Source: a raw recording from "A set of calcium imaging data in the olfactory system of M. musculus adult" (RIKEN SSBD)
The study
In vivo two-photon GCaMP imaging of the adult mouse olfactory system, from sensory neurons and their axon terminals in glomeruli to mitral/tufted (M/T) cells. The collection was made to compare activity during nasal airflow (natural breathing, artificial sniffing or continuous flow) and during odors at several dilutions.

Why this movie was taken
It is one odor recording of many, from a living, tracheotomized mouse. GCaMP3 (brighter when calcium rises) is in M/T cells; the rounded areas are inferred to be their dendrites in glomeruli. Odor: anisol 1:100; artificial sniffing, one cycle per 0.6 s (both inferred). Stimulus times are not recorded; onset near 55 s is inferred from signal timing, and the end is unknown. Both panels show the same 509 x 509 µm field (1.99 µm per pixel). Left: fluorescence in gray. Right: dF/F against 48-53 s: black no change, red +30%, yellow +80%, white +150% or more, blue -25%, cyan -50%. 88 frames, 0.429 s apart, 39.9-77.3 s of an 81 s recording. The 3-frame running mean blurs timing; sniffs are not resolved and flicker may be aliasing. No motion or bleaching correction.

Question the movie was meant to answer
Does calcium signal in M/T cells change around odor delivery, and if so where, when and in which direction?

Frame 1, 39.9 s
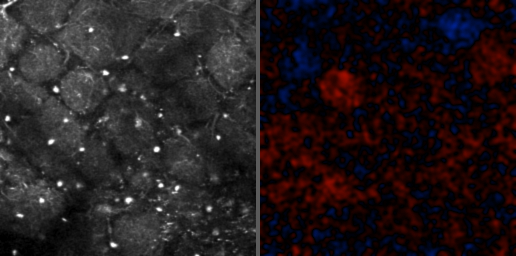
The dorsal olfactory bulb is at work here before the inferred odor onset, its glomeruli fluctuating modestly and not all in the same direction. Each rounded area, roughly 80-100 µm across, is probably one glomerulus filled with GCaMP3-expressing mitral/tufted dendrites, and fine processes run within and between some of them. The compact bright spots could be cell bodies, dendrites in cross-section or autofluorescent material; this frame cannot separate them.

From other work, sensory neurons expressing the same odorant receptor converge on a glomerulus and release glutamate onto mitral/tufted dendrites, while periglomerular and short-axon cells shape that drive through local inhibition. Airflow alone can excite sensory neurons, so artificial sniffing may sustain activity without odor. Anisol will test which glomeruli gain calcium, which lose it, and which ignore it.

At this moment one glomerulus left of center sits clearly above its 48-53 s level, another near the right edge and a diffuse area at lower left are weakly above, and two upper glomeruli are below. Because that reference lies later, these differences show that resting calcium is not constant. Spontaneous or sniff-driven activity is likely, though slow drift or bleaching could explain the diffuse part.

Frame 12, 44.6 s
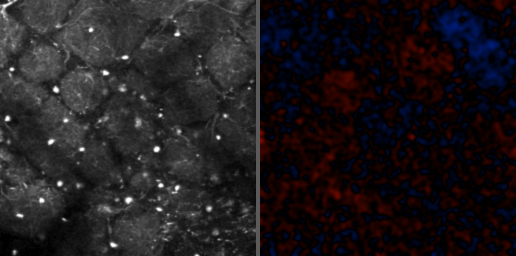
The glomeruli are still fluctuating on their own schedules before the inferred odor onset, with no response across the field. M/T dendrites in the right-edge glomerulus go from slightly above their reference calcium level to below it by about 41.6 s, and stay low for the remaining 3 s. Its upper neighbor starts low, rises briefly above reference near 42.5 s and is low again now. The glomerulus left of center falls to reference, rebounds by 41.6 s, then stays only weakly raised.

Because each change fills one glomerulus and spares its neighbors, sister M/T dendrites are probably sharing local excitation, from airflow-driven or spontaneous sensory input, and local inhibition could produce the dips. Sniff aliasing may contribute to quick reversals, but explains the sustained low poorly. The diffuse lower-left elevation largely faded within a second and partly reversed, so slow bleaching now looks a weaker explanation. Odor effects must exceed this background.

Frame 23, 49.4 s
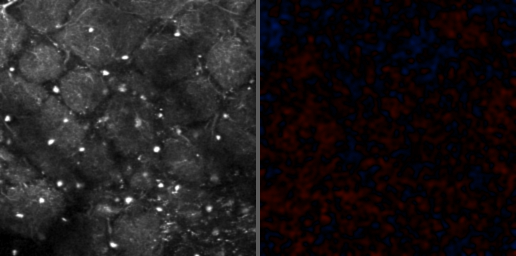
M/T dendrites are still fluctuating glomerulus by glomerulus, with no field-wide response before the inferred odor onset. The right-edge glomerulus and its upper neighbor recover from their low to near reference by about 46.3-46.8 s, then dip weakly again together near 48.1 s before recovering, so these lows are reversible and can recur within seconds. As they first recover, the round glomerulus at upper left, already slightly low, dips further from about 45.5 to 47.2 s, while its neighbor left of center stays raised. Both are back near reference by 47.6 s, and the second then falls slightly below it. The darker glomerulus toward the upper right declines more gradually from its raised level.

Opposite changes in neighboring glomeruli argue against focus shift or uneven bleaching as the main cause. They fit separate sensory drive, perhaps with lateral inhibition between glomeruli, though this timing cannot prove interaction. The map after 48 s should not be read as quieting: these frames lie inside the 48-53 s reference, which shrinks their own differences.

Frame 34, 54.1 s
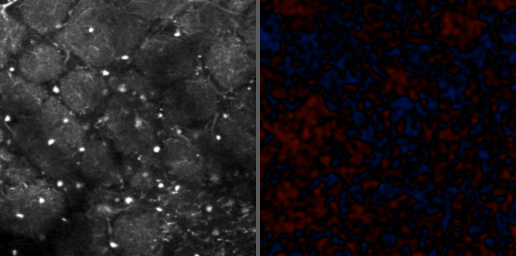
M/T dendrites keep up weak, local fluctuations, with no strong or lasting odor response yet. In the diffuse lower-left area, calcium swings below and above reference several times, with lows near 50.2, 51.9 and 53.2 s. This roughly 1.5 s rhythm is what a true 0.6 s sniff cycle would produce when sampled every 0.429 s, so sniff-locked sensory input probably drives it, and the running mean would hide most of its size. Tissue movement at the same rhythm remains possible.

The glomerulus left of center behaves differently: its dendrites dip near 51.1 s, rise near 53.2 s together with the area at its lower left, then return close to reference by 54.1 s while that neighbor stays slightly raised. The round upper-left glomerulus is low at 51.9-52.4 s. Such offset timing suggests separate drive or local inhibition. All these changes remain within the earlier background range, so none can be assigned to anisol.

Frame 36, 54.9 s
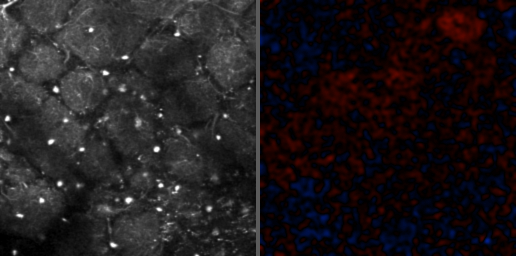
M/T dendrites in one glomerulus, the upper neighbor of the right-edge one, are gaining calcium, but only about as much as background activity has already produced there. Its weak rise at 54.1 s reaches about 10% at 54.5 s and slips to about 8% at 54.9 s, filling the glomerulus more than its surroundings. The same glomerulus rose by about 7% near 49.8 s, so shared spontaneous or sniff-driven input to its sister dendrites explains the outline as well as anisol would. Neighbors do not climb with it, which also argues against an odor reaching the bulb.

The glomerulus left of center rises by about 5% only at 54.9 s, with a faint increase across the middle of the field, again within its earlier range. The right-edge glomerulus barely changes. The lower-left area falls slightly below reference about 1.5 s after its last low, so its sniff-linked rhythm explains this better than odor-evoked inhibition. No change so far can be assigned to anisol; an odor response should be larger, persist and appear in several glomeruli.

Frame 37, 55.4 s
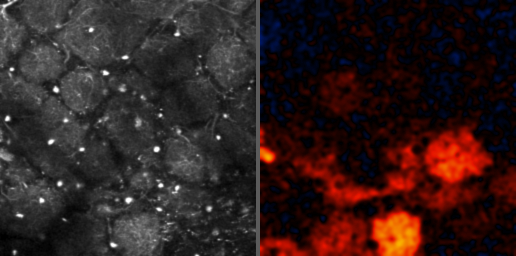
Anisol has probably now reached its receptors, because M/T dendrites in several lower glomeruli gain calcium abruptly. Between 54.9 and 55.4 s, the bottom-edge glomerulus rises by about 50% and the round one above and to its right by about 30%, far beyond earlier fluctuations. Both also brighten in raw fluorescence without moving, so strong sensory glutamate release onto sister dendrites explains this better than tissue shift. A compact structure at the left edge and an irregular band between glomeruli rise too, suggesting activated smaller glomeruli or M/T processes, and the area just below the right-hand responder gains about 12%. The bright spot beside that responder stays near reference, fitting autofluorescence or a silent cell. Because each frame averages three, the values understate a sudden rise and may place it slightly early.

The upper neighbor of the right-edge glomerulus is back at reference, so its rise at 54.9 s was probably background activity. The upper field's silence is not yet evidence of selectivity: if scanning runs top to bottom, its lines may predate onset.

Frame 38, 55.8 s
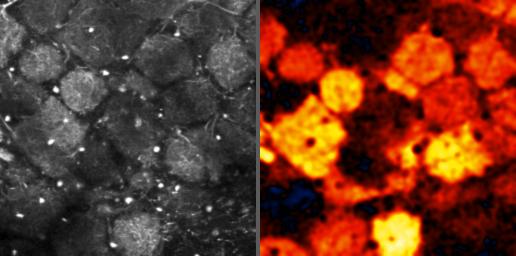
Anisol drive now reaches M/T dendrites across much of the bulb, but selectively. Within one frame, the round glomerulus left of center and the large area below it gain about 65% over reference, the darker upper-right glomerulus and its right-hand neighbor about 40-45%, and the round upper-left glomerulus about 35%. The bottom-edge responder reaches about 100%. The upper field's silence at 55.4 s was therefore probably scan timing, not selectivity, and part of the continuing climb is the running mean catching up.

Sharp borders now separate strong responders from the nearly flat central and upper-middle glomeruli. Different receptor affinities for anisol probably set these grades, with local inhibition possibly sharpening them. A high concentration, 1:100 if inferred correctly, would recruit many receptor types. Thin processes leaving two upper-right glomeruli rise too, consistent with calcium in M/T primary dendrites. Several bright spots stay near reference inside active tissue, strengthening the case for autofluorescence. Part of the lower-left area is slightly low, still within its background range, so inhibition is unproven.

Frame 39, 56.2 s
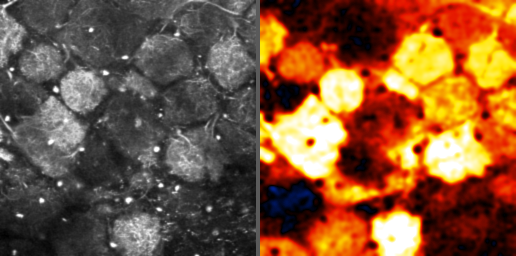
Anisol-driven calcium is still climbing in M/T dendrites, and the response grows mostly within the glomeruli already recruited. The left-of-center, large left, right-hand and bottom-edge responders reach about 125-140%, near the map's ceiling, which makes ranking them unreliable. The two upper-right glomeruli roughly double to about 80-95%, and their processes rise with them. The last two frames add nearly equal increments in raw fluorescence, as a three-frame mean of one abrupt jump would, so most of this climb probably reflects a fast onset being averaged, with further glutamate release and GCaMP3's own rise contributing less.

Growth is unequal: the round upper-left glomerulus adds only about 15 points, suggesting weaker drive or earlier restraint by inhibition. The glomerulus below the upper-right pair reaches about 65-70% in patches, perhaps from unevenly driven dendrites, though its dim baseline adds noise. Tissue between upper-right glomeruli also rises, from M/T processes or out-of-focus light. The central glomerulus reaches nearly 20%.

The upper-middle area stays nearly flat. The area below the right-hand responder stops rising at about 13%. The lower-left area stays near reference as a whole, so nothing there yet shows odor-evoked inhibition.

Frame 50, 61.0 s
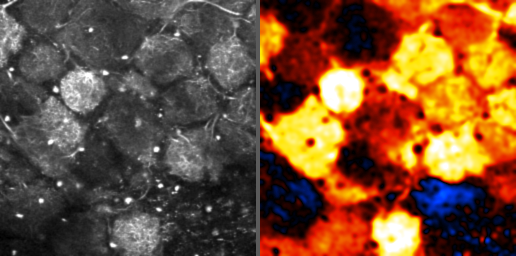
Anisol-driven excitation peaks and then wanes at a different rate in each glomerulus. M/T dendrites in the strongest responders are brightest at 56.7-57.1 s. Raw fluorescence, which escapes the map's ceiling, shows all of them ebbing by 61.0 s: the large left responder loses about 45% of its peak rise, the right-hand one nearly 40%, the bottom-edge one about 25% and the left-of-center one about 17%. One common fall in odor would not give such unequal losses; receptor adaptation or presynaptic inhibition of sensory terminals could. The round upper-left glomerulus is brief, falling from about 57% at 56.7 s to 9% by 57.9 s, and the compact left-edge structure is back at reference by 61 s, so early restraint by inhibition or brief glutamate release fits both.

The area just below the right-hand responder provides the first convincing suppression. After its small rise it drops below reference by 57.1 s and averages about -16% at 61.0 s, near -24% in its darkest parts. It falls while its neighbor stays near peak, so scattered light is a poor explanation. In other work, M/T signals are also suppressed away from activated glomeruli (PMC8474650); periglomerular or short-axon cells probably contribute here, though blood-flow changes remain possible.

The lower-left area rises to about 15% at 57.1 s, well above its background range, then returns to reference by 61.0 s. That looks like weak, delayed excitation, not inhibition.

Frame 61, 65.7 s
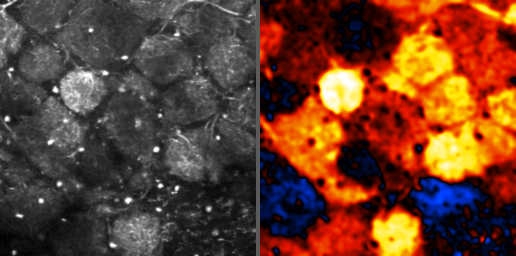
Anisol-driven activity is now separating into lasting and fading glomeruli. M/T dendrites in the large left responder fall from about 100% to 55-60% over reference, the right member of the upper-right pair from about 70% to 30%, the bottom-edge responder from about 135% to 90%, and a small glomerulus at the upper left edge from nearly 60% to 30%. The left partner loses less, from near 90% to 73%, the glomerulus below them holds at about 65-70%, and the left-of-center one declines only slightly, to about 125%. Receptor adaptation or presynaptic inhibition of sensory terminals could differ by glomerulus, and in other work bulb circuits add adaptation beyond that of the sensory input (PMC8474650). Gradual odor clearance, releasing low-affinity receptors first, would also fit.

Suppression below the right-hand responder is steady at about -17%. The lower-left area drifts from reference to only about -6%, barely outside its earlier range, so sustained inhibition there is not established. The upper-middle glomerulus remains within a few percent of reference, which argues against bleaching or focus drift as the cause of the declines. Lateral inhibition of airflow-driven activity probably explains the suppressed area, though blood-flow change remains possible.

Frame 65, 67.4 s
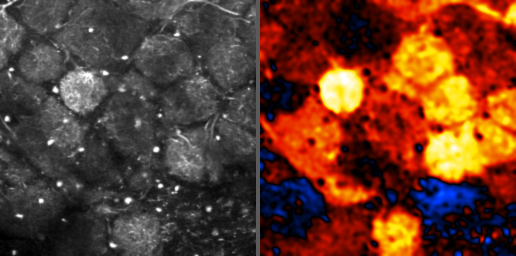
Anisol-responsive glomeruli keep diverging, and a few now gain calcium while others fade. M/T dendrites in the large left responder decline gradually to about 45% over reference, the bottom-edge one to about 65-70%, and the right member of the upper-right pair to just under 20%. Meanwhile the glomerulus below that pair regains a little, from about 65% to 73%, the right-edge area rises from about 55% to 65%, and the left-of-center and right-hand responders hold near 120% and 100%.

Opposite trends in neighbors rule out bleaching or simple odor clearance as the sole cause. Receptor adaptation or presynaptic inhibition probably drives the declines; where calcium rises, local inhibition may be easing, or excitation may be building again.

The area below the right-hand responder stays near -17%, supporting sustained inhibition there. The lower-left area remains only about 5% below reference, too little to separate from its background.

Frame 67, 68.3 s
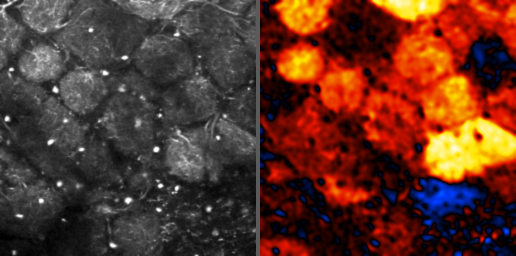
Anisol delivery has probably just ended, because M/T dendrites across the bulb switch state together, in opposite directions. The change is already visible at 67.8 s. By 68.3 s the left-of-center glomerulus has collapsed from about 120% to 40% over reference, the bottom-edge one from about 65% to 15%, and the large left responder to about 20%. Loss of sensory glutamate, then calcium clearance and GCaMP3 decay, would explain these falls.

Meanwhile the round upper-left glomerulus and its upper neighbor climb from 10-15% to about 60%, while the top-edge glomerulus and right-edge area reach about 90-95%. They brighten in raw fluorescence without tissue movement, so these look like true off responses, probably excitation released from odor-evoked inhibition or rebound firing. In other work, M/T glomeruli active after an odor differ largely from those active during it (PMC13066794). A changed airflow or second stimulus remains possible.

The right-hand responder stays near 100%, so its drive outlasts the switch, and the area beneath it stays suppressed. The lower-left area returns to reference, but by too little to tie it to the switch. The right member of the upper-right pair drops from just under 20% to reference, continuing a decline that began during the odor but now more steeply.

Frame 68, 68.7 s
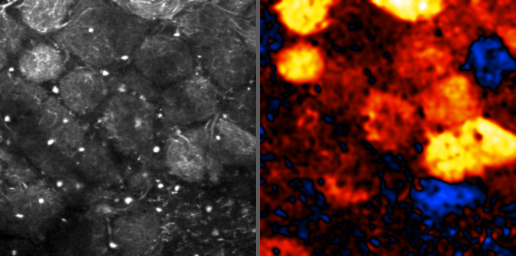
With anisol drive probably gone, the bulb is completing its switch into a post-odor pattern. M/T dendrites in the left-of-center glomerulus fall from about 40% to 15% over reference, while the large left and bottom-edge responders are almost at reference. The steps since 67.4 s are mostly what a three-frame mean makes of an abrupt drop, so the collapse itself probably took less than a second. Sensory glutamate must then have stopped quickly, followed by rapid calcium clearance.

The round upper-left glomerulus and its upper neighbor instead strengthen to about 75-85%, and the top-edge one to about 100%, supporting off excitation rather than leftover odor drive. The right member of the upper-right pair goes below reference throughout its outline, to about -9%. Post-odor inhibition, adapted sensory input or reduced spontaneous drive could cause it.

The left partner and the glomerulus below fall to about 27% and 47%. The central glomerulus keeps about 25% in patches. The right-hand responder drops from about 100% to 82%, the right-edge area holds near 100%, and the suppressed area beneath is unchanged, showing that circuits reset at different rates.

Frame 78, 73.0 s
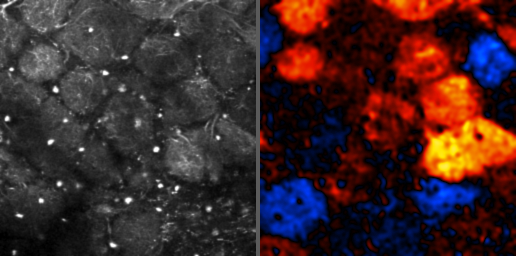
The bulb's post-odor pattern is lasting for seconds, as off excitation relaxes and suppression settles into more glomeruli. M/T dendrites in the top-edge glomerulus fall from about 100% to 35% over reference, the round upper-left one and its upper neighbor from 75-85% to 30-40%, and the right-edge area from nearly 100% to 55%. These declines take over 4 s, far slower than the switch itself, so GCaMP3 decay alone explains them poorly; ongoing firing is probably waning. It does not wane smoothly: the upper-left glomerulus drops to about 38%, rebounds to nearly 60% at 71.3 s, then falls again, as a renewed burst of M/T firing would produce.

The right member of the upper-right pair sinks from -9% to about -18%. A small glomerulus at the upper left edge, strongly excited during the odor, settles near -12%. The lower-left area leaves its background range after 69.6 s and reaches about -14%, filling a rounded, glomerulus-like outline. Post-odor inhibition, adapted sensory neurons or reduced airflow drive could lower calcium in all three. The bottom-edge responder slips slightly below reference, perhaps for the same reason.

The right-hand responder eases to about 70%, while the left partner of the upper-right pair holds near 25% and the glomerulus below it near 45%, so a uniform focus shift or bleaching is unlikely.

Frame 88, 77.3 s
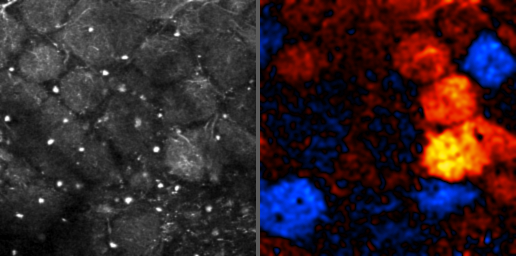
Off excitation is now fading in most glomeruli, while suppression and one odor-recruited response outlast it. M/T dendrites in the round upper-left glomerulus fall from about 30% to 13% over reference, mostly by 75.2 s, and its upper neighbor nearly reaches reference. The central glomerulus loses its patchy signal by about 76 s. The off drive was therefore transient, probably rebound or disinhibition that wanes over several seconds.

The right-hand responder fluctuates but still holds near 60-65%, whereas the adjoining right-edge area declines steadily from about 55% to 28%. Separate inputs would explain this split; slowly clearing odor at high-affinity receptors or persistent M/T firing could sustain the first. The two glomeruli above them also keep about 20% and 37%.

The lower-left area deepens to about -20% and matches the right member of the upper-right pair, about 9 s after the switch; the area below the right-hand responder stays near -16%. Lasting inhibition, adapted input or reduced airflow drive is likely, since the sharp glomerular outlines beside unchanged or excited neighbors argue against bleaching. In this trial, calcium thus changes in both directions, glomerulus by glomerulus, though unrecorded stimulus times keep the "off" label provisional.

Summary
In the olfactory bulb, sensory neurons sharing one receptor type drive mitral/tufted (M/T) dendrites in a common glomerulus, while local interneurons restrain them. Before about 55 s, M/T calcium fluctuated weakly, glomerulus by glomerulus, with a probable sniff-linked rhythm at lower left. From 55.4 s, many glomeruli brightened almost at once, several reaching the map's 150% ceiling by 56.7 s, while others stayed nearly flat. Anisol probably bound their receptors with different affinities.

Responses then diverged: the round upper-left glomerulus faded by 58 s, the large left and right-hand responders over several seconds, and the left-of-center one only slightly before about 67 s. The area below the right-hand responder rose briefly, then was suppressed from 57 s. From 67.8 to 68.7 s most excited glomeruli collapsed together while others rose, probably at odor offset. These rises mostly waned by 77.3 s, whereas the lower-left area and the right member of the upper-right pair sank to about -20% and the right-hand responder stayed near 65%.

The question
Yes: M/T calcium changes in both directions, far beyond the baseline fluctuations of 39.9-54.9 s. Increases start at 55.4-56.2 s in many glomeruli, especially left-of-center, large left, right-hand and bottom-edge ones. During the odor the clear decrease is below the right-hand responder, from 57.1 s, to about -17%. The lower-left area is first weakly excited (about 15% at 57.1 s) and clearly low only after 69.6 s. A second switch at 67.8-68.7 s brings falls, new rises and, in glomeruli at the right and left edges that had been excited, lasting lows.

The movie shows where and in which direction clearly, but answers the question only partly. Two further anisol trials of the same field repeat the onset pattern, the suppressed area and the switch, with about 12.5 s between onset and switch in all three. That makes spontaneous activity an unlikely cause. Stimulus times are still unrecorded, so latency and the "off" label are provisional, and without a blank, anisol cannot be separated from an effect of the airflow or valve.

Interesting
1. The top-edge and two upper-left glomeruli and the right-edge area rise as others collapse. This could be rebound or release from inhibition; similar M/T off responses, largely in different cells from the on responses, are known (PMC13066794). The rise is certain and recurs in both other trials; calling it an off response is fairly certain. Test: vary odor duration with a recorded valve signal, then block GABA receptors locally.

2. The right member of the upper-right pair falls continuously from about 110% at 57.9 s to -9% at 68.7 s and -20% by 76 s. In one other trial it passes below reference about 2 s before the switch, so odor offset alone cannot explain the reversal. It also dipped spontaneously at 41.6-46 s, so it may have ongoing drive that inhibition or sensory adaptation can remove. The reversal is firm, the cause a guess. Test: image sensory terminals and M/T dendrites together, with and without airflow.

3. The right-hand responder stays active beside a suppressed area long after the switch. It could retain odor-driven input and inhibit its neighbor. However, in the other trials it has faded to about 30-50% by 77.3 s while the neighbor stays equally low, so strength of activity and suppression do not simply track each other. Persistence is firm; the link is speculative. Test: monitor odor clearance, then stimulate that glomerulus alone optogenetically and check the neighbor, including for blood-flow effects.

